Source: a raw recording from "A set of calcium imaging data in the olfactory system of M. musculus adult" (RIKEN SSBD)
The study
The authors use in vivo two-photon GCaMP imaging in adult mice to record olfactory sensory neurons, their axon terminals in glomeruli, and mitral/tufted cells, comparing activity during nasal airflow (natural, artificial sniffing or continuous) and during odors at several dilutions.

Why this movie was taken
It is one of a series with benzaldehyde/ethyl hexanoate mixtures under periodic or continuous airflow. Here the mixture is 'BZehx' 1:10000 (from the file label; proportions unknown) with periodic airflow, one artificial sniff per 0.6 s (inferred). The cells are mitral/tufted, probably dendrites in glomeruli (inferred); GCaMP variant not recorded. Both panels show the same 509 x 24 µm strip, 0.66 µm per pixel before 3x enlargement. Top: fluorescence in gray, lightly smoothed. Bottom: dF/F against the 41-46 s mean, blurred by 4 µm: black no change, red +30%, yellow +80%, white +150% or more, blue -25%, cyan -50%. 188 frames, 0.106 s apart, each the mean of 3 scans, cover 41.0-60.8 s of a 315 s recording. Stimulus times are not recorded; the first of six odor presentations is inferred to start at about 48 s. No motion or bleaching correction; detector offset not subtracted.

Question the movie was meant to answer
Does fluorescence along the strip change around the inferred odor time or with the sniff cycle, and if so where, when and in which direction?

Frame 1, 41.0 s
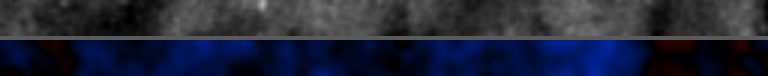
Mitral and tufted cells, the output neurons of the olfactory bulb, are probably being imaged here through their apical dendrites. Each cell typically sends one such dendrite into a single glomerulus, where axons of sensory neurons sharing one odorant receptor release glutamate onto it. Periglomerular and short-axon cells shape that drive by inhibition, so an odor can raise or lower a glomerulus's output. GCaMP reports the resulting calcium with a lag. Airflow alone can also matter: many sensory neurons respond to mechanical pressure, so each artificial sniff, inferred at one per 0.6 s, may pace the bulb before any odor arrives. The experiment asks how a benzaldehyde/ethyl hexanoate mixture changes that activity.

In this pre-odor frame the brighter patches, tens of micrometres across, fit glomerular neuropil; the dim gaps between them could be vessels or cell-poor borders. Calcium is slightly below its 41–46 s mean across much of the strip, by about 2–7% in most patches and about 11% in the broad bright patch beside the dark gap near one end. That shared dip would suit a trough between sniff-driven rises, but slow drift or tissue movement could also produce it, and one frame cannot separate them. The slight positive values in the gap rest on little fluorescence and say little about activity.

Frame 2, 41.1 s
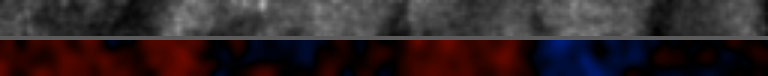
Calcium rises quickly across much of the strip, as expected if many mitral and tufted dendrites receive a shared burst of excitation. Within about 0.1 s, the far end and the broad neuropil patch across the middle from it go from below their baseline means to about 6–8% above. The patch nearer the far end turns positive mainly along its outer edge (about +4% on average). The broad patch beside the dark gap also recovers but stays about 5% below its mean, and the middle only returns to near zero.

These differences partly follow the dim borders between patches, so neighbouring glomeruli may differ in the strength or timing of their drive. A sniff-driven volley from mechanosensitive sensory neurons is a plausible cause, since the odor is not expected for several seconds, but only a repeat at about 0.6 s would support that. The speed makes slow drift an unlikely explanation for the earlier dip. Bright landmarks barely shift sideways, yet movement in depth could still contribute.

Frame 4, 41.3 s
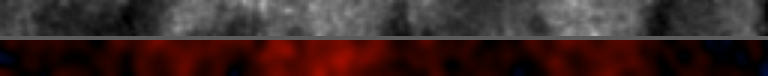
The glomeruli now appear to peak in turn rather than together, so their mitral and tufted dendrites probably receive the same sniff-linked drive at different delays. The far end and the early patch next to the middle reached a plateau of about +6–8% by 41.1–41.2 s and are already falling. The early patch nearer the far end peaked about 0.1 s ago, near +10%, and has lost little. Meanwhile the middle neuropil climbs from near zero to about +13%, mostly in the last 0.1 s, and the broad patch beside the dark gap climbs from below its mean to about +8%.

So the difference noted earlier is at least partly timing, not just strength. Sensory inputs may respond to airflow at different latencies, or local inhibition may delay some output cells. Cell type could add to this: tufted and mitral cells lock to different sniff phases in one study [PMC7378796], although their inhalation-linked timing overlapped greatly in another [PMC6597857]. Staggered peaks argue against a uniform brightness shift, but not against uneven movement in depth.

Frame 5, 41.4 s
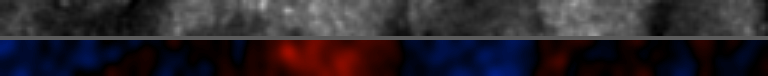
The shared excitation is fading in most glomeruli, while the mitral and tufted dendrites in the middle stay active. Calcium there eases only from about +13% to +10%, though the active area has narrowed. The neighbouring early patch, across a dim border, drops from slightly above its mean to about 5% below it, as does the far end. The early patch nearer the far end falls to its mean, and the broad patch beside the dark gap loses most of its late rise.

Late onset and a longer hold in the middle fit a glomerulus whose sensory input arrives later or lasts longer, or whose output cells are less curtailed by local inhibition. Values below the mean need not signify inhibition: the baseline averages over whole sniffs, so a trough would fall below it. The fall in about 0.1 s is quick for many GCaMPs, which keeps depth movement plausible, but the sharp contrast between neighbours argues against uniform dimming. A full sniff cycle has not yet passed.

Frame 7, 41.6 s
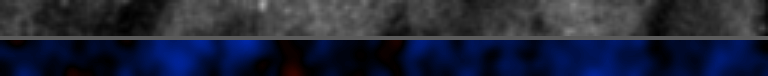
Excitation has now drained from nearly all the glomeruli, returning the mitral and tufted dendrites to a trough about one inferred sniff cycle after the first. Calcium in the middle neuropil decays last: it drops from about +10% to +3% in about 0.1 s, then to around its mean. The early patch nearer the far end and the broad patch beside the dark gap sink to about 8–9% below theirs. The far end and the other early patch, which fell ahead of them, bottomed at about −11% some 0.1 s ago and have already regained more than half of that, so they are starting to recover while the other two are still low.

The return after about 0.6 s strengthens the sniff-paced reading, but only a second staggered rise would confirm it. Fading sensory input, probably aided by periglomerular inhibition, could end each burst. Breathing- or airflow-linked depth movement could share this period, although the middle's delayed fall argues against uniform dimming.

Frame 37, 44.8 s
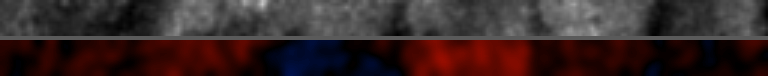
The mitral and tufted dendrites keep cycling through the same staggered rise and fall, one crest about every 0.6 s, which supports airflow-paced drive before the odor is due. In companion recordings of this field under continuous airflow, the far end and three patches lose most of this rhythm (about 8–12% amplitude here, under 4% there). Calcium crests most recently around 44.2–44.3 s, reaches a trough by 44.5–44.6 s and is high again now. The early patch next to the middle recovers first and is now near +14%, while the broad patch beside the dark gap bottoms and crests about 0.1 s later. Their repeated offset across a dim border favours separate glomeruli with different input latencies, although depth movement locked to airflow remains possible.

The middle neuropil drops out of the rhythm step by step: its late rise shrinks from about +13% at 41.3 s to +7% near 42.0 s and +5% at 42.7 s, after which it only hovers within about 5% of its mean. Its late hold is therefore not a fixed property. Sensory drive there may be adapting, or local inhibition may be growing.

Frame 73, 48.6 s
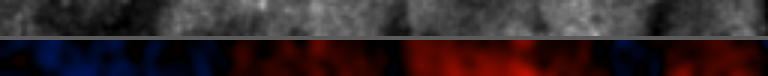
Any odor drive is not yet distinguishable by size from the ongoing rhythm: about 0.6 s past the inferred onset, mitral and tufted dendrites still stay within roughly ±15%, the range seen before. The time for odor to reach the epithelium, plus GCaMP's lag, could explain this, or these glomeruli may respond weakly.

The cycle itself is less orderly. Calcium sinks almost everywhere around 48.1–48.2 s, by about 9–12% in most patches and 5% in the middle, then the far end and the early patch next to the middle recover by 48.3 s. The broad patch beside the dark gap follows about 0.1 s later, and the early patch nearer the far end regains only about its mean. The early patch next to the middle then dips to about +1% at 48.5 s and jumps to about +12% as the middle reaches +5% and the patch beyond the gap +7%, while the far end falls to about its mean or just below.

That second rise comes only about 0.2 s after the previous crest, out of step with the rhythm. It could be an extra sensory volley or the first odor input, but one instance, with depth movement possible, cannot decide.

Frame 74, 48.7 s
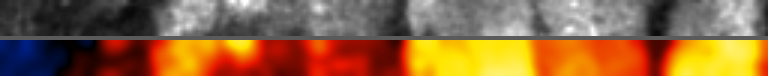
The mixture has now probably reached the sensory epithelium, because most glomeruli switch together into excitation well beyond their sniff rhythm, about 0.7 s after the inferred onset. Within 0.1 s, mitral and tufted dendrites in the glomerulus already near +12% climb to about +85%, as does the patch beyond the narrow dark gap. The patch between them reaches about +50%, and on the other side of the middle dendrites rise from around or below their mean to about +50%, locally +70%. The middle itself gains less, to about +20%, and the dim far end falls to about 7% below its mean, the trough of its own cycle.

So large, synchronous a rise suggests a strong glutamatergic volley from receptors with differing sensitivities. Amplitude steps at the glomerular borders and the unresponsive end argue against a global brightness change, and nearly unshifted landmarks make depth movement a weaker explanation. The rise at 48.6 s, which I left undecided, now looks more like the leading edge of this response.

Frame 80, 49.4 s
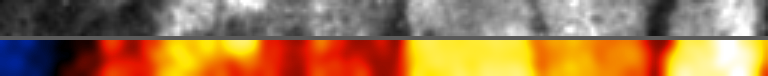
The odor response comes in pulses: mitral and tufted dendrites complete one large burst, partly relax and are driven up again about 0.6 s later. Calcium crests around 48.8–48.9 s, near or above +100% in the strongest glomeruli, falls until about 49.2 s, then climbs again, most steeply in the early patch next to the middle (about +60 to +95%) and beyond the dark gap. The spacing matches the sniff period, but it need not come from sniffing: under continuous airflow the same field also gives two odor bursts about 0.6 s apart, so the odor itself may arrive in pulses.

The trough stays well above baseline, whereas earlier troughs fell below it. Odor probably keeps receptors active between pulses, with slow GCaMP decay adding to the carry-over. Glomeruli relax unequally: the patch beyond the gap keeps about +90%, while the middle drains to roughly +15–20%, perhaps through weaker input or stronger local inhibition.

The middle's weak gain at 48.7 s was partly delay, since it reached about +75% by 48.9 s. The far end rises only to slightly above its mean around 49.0 s before sinking below it, which fits little or no odor drive there.

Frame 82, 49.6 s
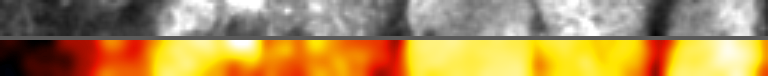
The second odor-driven burst spreads across the responding glomeruli and levels off, with their mitral and tufted dendrites again reaching it at staggered times. Calcium beyond the dark gap is already near its crest and slips slightly, while the patch beside the gap climbs late, from about +60% to +85%, almost all within the first 0.1 s. The patch nearer the far end rises to over +90%, and the middle climbs from about +30% to just over +50%. Little more is gained by 49.6 s, so fresh sensory drive is probably now balanced by calcium clearance, inhibition and indicator decay.

One compact, bright structure bordering the middle reaches about +150%, perhaps a strongly driven dendritic tuft or tufted-cell body.

The dim far end recovers from about −9% to just above its mean, about 0.6 s after its last crest. It is therefore probably still sniff-paced with little odor drive, and its dips need not mean odor-evoked inhibition. Depth movement or scattered light could contribute there.

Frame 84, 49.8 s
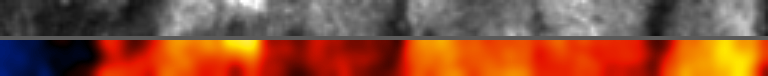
The second odor-driven burst is now ending across all the responding glomeruli, as expected when receptor drive fades and calcium is cleared from mitral and tufted dendrites. The glomeruli fall almost in step. By 49.7 s each has lost about a fifth to a third of its rise, and by 49.8 s about half or more: the middle drops from just over +50% to +20%, the patch beside the dark gap from about +85% to +35%, and the two early patches flanking the middle from over +90% to just under +50%. Calcium stays highest in the compact structure bordering the middle and beyond the gap, both near +70%. This residue again fits slow indicator decay, probably with lingering odor drive.

The far end sinks from slightly above its mean to about −7%, within its usual sniff swing. Fluorescence there falls by only about a tenth, against roughly a quarter in the responding glomeruli, so one uniform depth movement cannot account for the collapse, although a small airflow-locked component remains possible.

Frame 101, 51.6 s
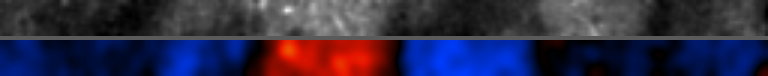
The odor response has collapsed and then reversed its pattern: most glomeruli fall below baseline, while mitral and tufted dendrites in the middle, among the weakest responders earlier, are excited afresh. No third burst follows. Calcium in the middle bottoms within a few percent of baseline at 50.0–50.1 s, climbs to about +13% by 50.3 s, then begins strong pulses, near +32% around 51.0 s, +8% at 51.4 s and +24% now. Its excitation is thus a second response and not a remnant of the burst.

Over the same period the early patch next to the middle sinks to about −20% and the one nearer the far end to about −5 to −15%. Neither regains its mean after about 50.2 s, across two sniff cycles, so unlike the earlier dips this is not just a trough. The patch beside the dark gap still swings, from about −19% to −3%.

Odor may have ended, leaving weakened or adapted sensory input, or inhibition, in most glomeruli; in other recordings, suppressed mitral/tufted calcium usually accompanied reduced glutamate input [PMC8059884]. The middle could receive later input or be released from its neighbours' inhibition. Opposite changes across sharp borders argue against uniform dimming. The far end keeps cycling around its mean.

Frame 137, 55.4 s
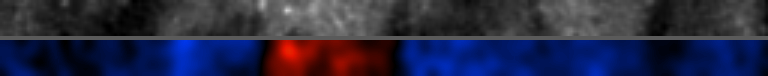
The glomeruli have settled into a lasting split about 7 s after the inferred odor onset: mitral and tufted dendrites in the middle stay excited, while suppression eases next door. Calcium in the middle cycles between about +5–15% and +17–35% and never falls below its mean, so persistent sensory input or prolonged output-cell excitability is likelier than slow indicator decay. The early patch next to it stays about 11–21% below its mean until 53.6 s, then begins to swing again and reaches about −2% near 55.0 s, which suggests waning inhibition or recovering sensory drive. The broad patch beside the dark gap still crests above its mean in some sniffs (about +11% at 52.6 s) but dips lower than before between them. The other early patch mostly stays mildly low. Bleaching explains little, because the far end keeps nearly its pre-odor mean.

The middle reaches its low as the far end and the patch beyond the gap crest, about 0.3 s before its own peak, consistent with delayed drive or cross-inhibition. A compact bright structure and a fine dendrite-like process within it brighten and dim most in each cycle. They stay in place and remain faintly visible at the lows, and the odor burst brightened the same structures, so calcium in these processes explains the cycle more simply than depth movement, which is not excluded.

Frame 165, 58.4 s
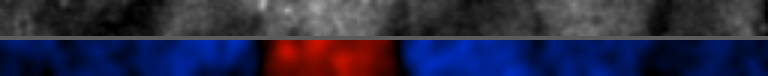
The glomerular network is drifting back toward its pre-odor rhythm, while mitral and tufted dendrites in the middle remain raised about 10 s after the inferred odor onset. The early patch next to the middle, still peaking at about −3 to −7% until 57 s, now regains its mean at 57.4 s and again at 57.9–58.0 s, so its suppression is probably easing. The broad patch beside the dark gap crests at about +6–7% in some sniffs (55.7, 56.2 and 58.1 s) and near its mean in others. The early patch nearer the far end reaches its mean only at its crests and averages a little below it.

The neighbours follow the pre-odor order: the far end and the early patch next to the middle crest at 57.9–58.0 s, the broad patch about 0.1–0.2 s later. The middle follows at 58.1–58.3 s, still swinging between about +6% and +30%.

Persistent sensory input or lasting output-cell excitability could hold it up. Slow focal drift is a weaker explanation, because its landmarks stay in place and the neighbouring far end keeps its pre-odor mean and swing.

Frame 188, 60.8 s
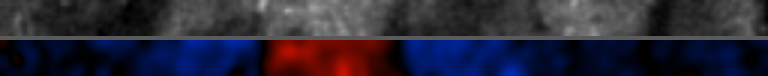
The glomerular network is back on a sniff rhythm close to its pre-odor timing, but it has not fully recovered: mitral and tufted dendrites in the middle still peak high about 13 s after the inferred odor onset, and the early patch next to it still averages about 8% below its baseline. The far end crests at +8–10% around 60.4–60.5 s, whereas that early patch crests with it at only about −3%; before odor it rose above +10%. The broad patch beside the dark gap follows at 60.5 s, near +6%, and the middle holds about +25% from 60.5 to 60.7 s while its neighbours already sink. The early patch nearer the far end briefly reaches its mean at 60.4 s.

The middle's peaks show no clear decline (about +25–38% in this interval), but between them it drops to about +7–11%, and it falls from about +25% to +14% in the last 0.1 s. So the excitation looks like large, late bursts on a small raised floor and not a steady plateau. Late-arriving input or cross-inhibition could explain this; movement in depth is not excluded, but the far end's unchanged swing makes it unlikely to be the main cause.

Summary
Mitral and tufted cells, probably imaged through their apical dendrites, receive glutamate from sensory axons in separate glomeruli and are restrained by local inhibition. Before the expected odor, most glomeruli rose and fell by about 5–12% with a period of 0.6 s at staggered times, the far end and the early patch next to the middle leading others by about 0.1 s. The middle joined this rhythm only in the first cycles. At 48.6–48.7 s most glomeruli switched together into strong excitation. Two bursts peaked near 48.9 and 49.5 s, at about +75% in the middle's first burst and above +100% in the strongest patches, while the far end stayed close to its usual cycle.

All responses then collapsed. The middle came within a few percent of baseline at 50.0–50.1 s and was excited again, in regular pulses from about 50.9 s until the end (about +5–14% at the lows, +17–38% at the peaks). Meanwhile the early patch next to it fell to about −20% until 53.6 s, and other patches fell more mildly. By 58–61 s most neighbours were near their earlier rhythm, but that early patch still averaged about 8% low.

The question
The movie answers most of it. A change near the inferred odor time is clear: calcium rises sharply across most glomeruli at 48.7 s, but not at the far end, then falls below baseline in several and is raised in the middle. Unequal amplitudes and opposite signs across sharp borders exclude uniform brightening. The early bursts recur at nearly the same time in three companion recordings of the same field, which supports a stimulus, although its time is not recorded and identity comes from file labels.

Modulation at the sniff period is also clear. In the far end and three large patches it has 8–12% amplitude before odor here, recurs in the other periodic recording and drops below 4% in both continuous-airflow recordings, so it depends on airflow pulses. The odor bursts do not: two bursts about 0.6 s apart also appear under continuous airflow, so the odor itself may be pulsed. How much of the rhythm is neural is not fully settled, since movement in depth cannot be measured. However, sniff-locked sideways shifts are below 0.1 µm, and the middle's rhythm grows about fivefold after odor while the far end's stays the same, which favours calcium.

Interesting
1. The middle responds in two phases: an early burst, then, after a near return to baseline, excitation for some 10 s. With the same mixture label under continuous airflow it is again raised (about +9–12%), but only by about 1–3% in the two recordings with the EHXbz label. That points to the stimulus and away from focal drift; confidence is moderate, with one trial each. Repeated trials imaging glutamate release and calcium together would show whether late input drives it.

2. Suppression and the middle's excitation can separate. With EHXbz under periodic airflow the early patch next to the middle falls to about −14% while the middle stays near baseline; with this mixture under continuous airflow the middle is raised while that patch falls only about 3%. So inhibition from an excited middle is not needed for the suppression. Loss of sensory drive is a good alternative, since suppressed mitral/tufted calcium nearly always came with reduced glutamate in another study [PMC8059884]. Imaging glutamate there, then blocking GABA receptors locally, would separate these.

3. Odor appears to open the middle to airflow: its 0.6 s modulation grows from about 2% to 10% amplitude, peaking about 0.2 s after the far end. Under continuous airflow the late excitation lacks these strong pulses (about 3%), as expected if airflow paces them. Whether odor changes sensory gain or the bulb's inhibition is a guess; recording airflow, changing its period and adding a calcium-independent reference dye would test it.

